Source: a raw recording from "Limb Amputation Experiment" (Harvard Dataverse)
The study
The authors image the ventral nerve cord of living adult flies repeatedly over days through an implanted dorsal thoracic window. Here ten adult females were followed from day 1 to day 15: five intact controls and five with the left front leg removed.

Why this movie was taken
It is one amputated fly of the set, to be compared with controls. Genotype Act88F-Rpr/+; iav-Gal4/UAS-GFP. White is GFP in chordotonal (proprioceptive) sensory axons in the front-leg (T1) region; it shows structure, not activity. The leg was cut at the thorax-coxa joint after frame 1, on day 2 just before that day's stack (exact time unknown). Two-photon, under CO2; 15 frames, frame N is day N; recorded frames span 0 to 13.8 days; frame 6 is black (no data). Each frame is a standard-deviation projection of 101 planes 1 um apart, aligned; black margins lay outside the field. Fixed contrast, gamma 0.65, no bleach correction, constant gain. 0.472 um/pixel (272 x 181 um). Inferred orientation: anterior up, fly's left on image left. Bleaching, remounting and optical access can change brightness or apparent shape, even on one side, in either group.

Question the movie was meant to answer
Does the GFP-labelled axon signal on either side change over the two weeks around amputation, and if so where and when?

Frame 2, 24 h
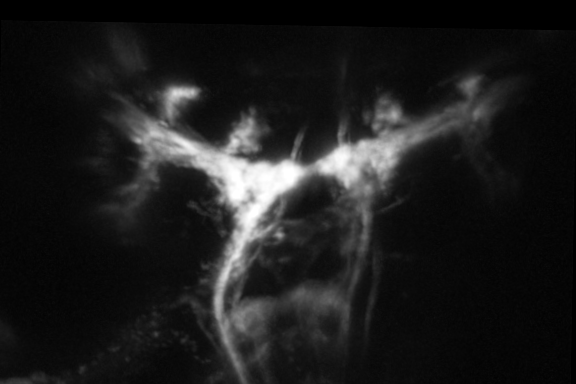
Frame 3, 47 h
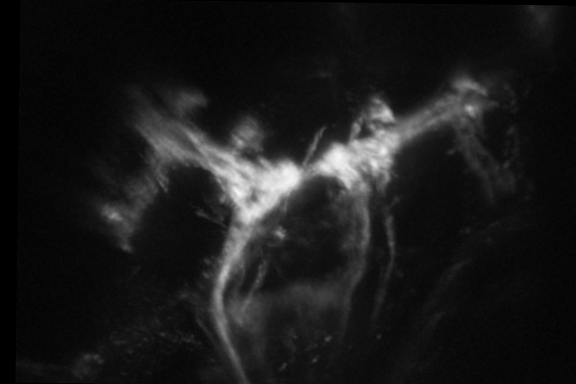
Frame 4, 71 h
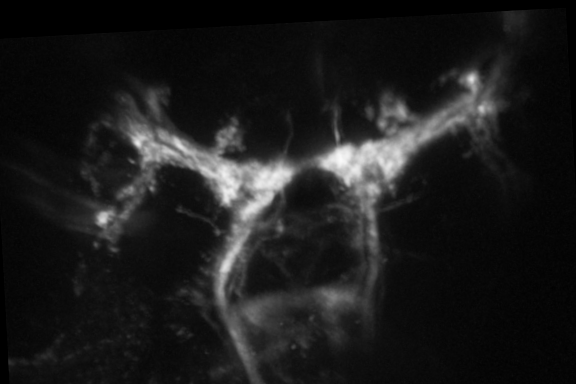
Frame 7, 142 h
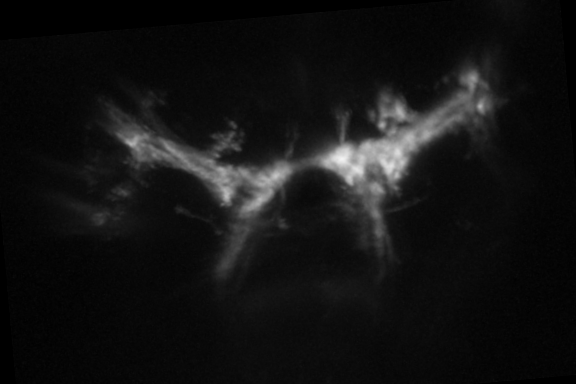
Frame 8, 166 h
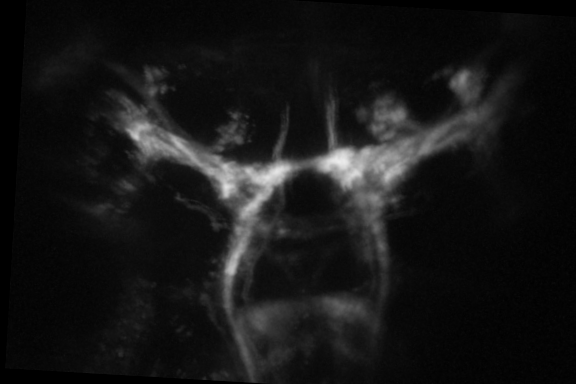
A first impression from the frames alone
The anterior tuft is lost days before the neighbouring tract and terminals. Seen: the left tuft is solid at 24 h, dimmer at 47 h, separate clumps at 71 h and faint from 95 h onward, and it does not return when the adjacent tract is seen well at 71 and 166 h; the right tuft stays bright. Inference: this branch class degenerates or is cleared first, or it contains only leg axons so nothing masks its loss. Different vulnerability among proprioceptor subtypes is possible but untested here.

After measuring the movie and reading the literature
Severed-leg tuft fades alongside neighbours, not days earlier
After a fly's left front leg is cut off, a small tuft of sense-organ axons in its nerve cord fades to faint specks in all four amputated flies checked, but in none could it be shown to go days before the neighbouring axon endings.

A leg chordotonal axon cut at the thorax-coxa joint is separated from its cell body, so its arbor in the nerve cord should degenerate and be cleared (established; comparable front-leg injury in PMC5565368). The first reader thought one arbor, the small tuft in front of the left terminal field, goes days before its neighbours.

What counts against my own reading first. Intact flies are not flat: control tuft left/right ratios end at 0.69 and 0.56 while their terminals stay near 1.03, so part of any extra tuft loss is unrelated to the cut. In this movie the late tuft-to-terminal double ratio (0.54) is no lower than in control 4 (0.53); only the other three amputated flies (0.33-0.39) fall below both controls. One fly, LR3, cannot be timed, and LR4 shows a lead of less than a day. Axon origin, subtype and depth could not be tested.

The dimming itself is real. The left tuft's ratio falls to 0.08-0.22 in 4 of 4 amputated flies and in 0 of 2 controls. In LR_fly2 it breaks into puncta by days 3-4, and specks remain at 331 h.

The ordering does not hold up. With each curve given its own floor, half-times for tuft and medial terminals are 1.69 and 1.68 d in this fly, 2.59 and 2.94 in LR4, and 3.61 and 3.62 in LR5; a synthetic two-day lag in those data is recovered. Removing every pixel that ever saturates keeps the gaps within 0.4 d. A lead of days is thus demonstrated in 0 of 4 and unlikely in three. Daily frames cannot resolve hours, and the lateral tract was too unstable to time.

The impression of earliness has ordinary sources. The tuft ends lower, so a 'below half' rule calls it first in 4 of 4 flies (1.9 versus 2.8 d here). It sits on a dark background, and 31-49% of the neighbouring terminal field is saturated in the first two frames. The standard-deviation projection, which mixes depths and favours contrast, could add to this, though not to a loss confined to the cut side of cut flies.

The best reading is concurrent loss after the cut, with more residue among the terminals. That the residue is axons not cut, as the first reader's second suggestion implies, is plausible but inferred. Different vulnerability is neither needed nor shown.

The source paper (PMC9411199) already reports degradation heterogeneous across regions in these flies and offers both explanations; its figures could not be seen. What remains is a modest check: unequal residue is easily mistaken for unequal timing.

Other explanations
1. Faster degeneration or clearance of one subtype. For: LR4 lead of 0.01-0.46 d by ROI, 0.34-0.98 d by local contrast, and LR5 gap 0.37 d in one version; the source paper suggests varying robustness. Against: no gap in LR2; an injected 2-day lag is recovered in LR2, LR4 and LR5. Lead under about a day: 20%; lead of days: 5%. LR3 cannot exclude one (interval up to 4.2 d).

2. Tuft moved out of depth, or focus/tilt. Explains single days (LR2 frame 3; LR3 frame 4 right tuft). Against as main cause: same side in 4 of 4 amputated and 0 of 2 controls, puncta still resolved in place. About 2%.

3. Bleaching or window-related one-sided dimming. Control tuft L/R falls to 0.69 and 0.56 while control terminals stay near 1.03, so this contributes to the decline and to the tuft-terminal difference. As sole cause about 3%, since amputated tufts reach 0.08-0.22 and fragment.

4. Projection, display and saturation. A standard-deviation projection weights contrast and mixes depths, so it may exaggerate an isolated tuft and hide terminal loss. It can produce the apparent earliness; it is unlikely to produce a side- and group-specific loss.

5. Terminal residue is uncleared debris, not uncut axons: 15-20%, not separable here.

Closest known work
Nearest: PMC9411199 (passages opened). Same flies; left T1 chordotonal terminals degrade, heterogeneously across ROIs, both explanations given. Left as new: only the separation of half-time from residual level for this tuft, in four flies, with a mixed control result.

PMC5565368 (passages opened): GFP Gr22c gustatory axons in the prothoracic neuromere two days after front-leg injury; Wlds blocks degeneration, clearance needs Draper. Same kind of event; different cell type, single time point, confocal snapshots.

PMC12048489 (passages opened): EM reconstruction of front-leg femoral chordotonal club, claw and hook axons; no injury, does not identify this tuft.

PMC7752136 (passages opened): subtype functions and circuits; no injury.

PMC10442544 (passages opened): review of fly axon-injury models; no chordotonal subtype timing in passages seen.

PMC5034330 (title and opening only): slow clearance in aged flies; a lead.

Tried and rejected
Lateral-tract L/R as a timing comparator: too sensitive to daily tilt. Posterior-lateral left loop: strong loss in amputated flies, but no usable right partner in several and bad days. Half-threshold timing: biased by unequal floors. Day-to-day stability of the residual puncta: late pattern correlation 0.35 (LR2), 0.67, 0.34, 0.10 against 0.68 and 0.78 in controls; only LR3 suggests a stable residue. My first claim that the tuft's lower floor is cut-specific in all four flies: withdrawn for LR2 after the control double ratio. Saturated-pixel removal left the timing result unchanged except LR3, whose terminal fit hit its lower limit. Subtype identity of the tuft: not settled by papers opened.

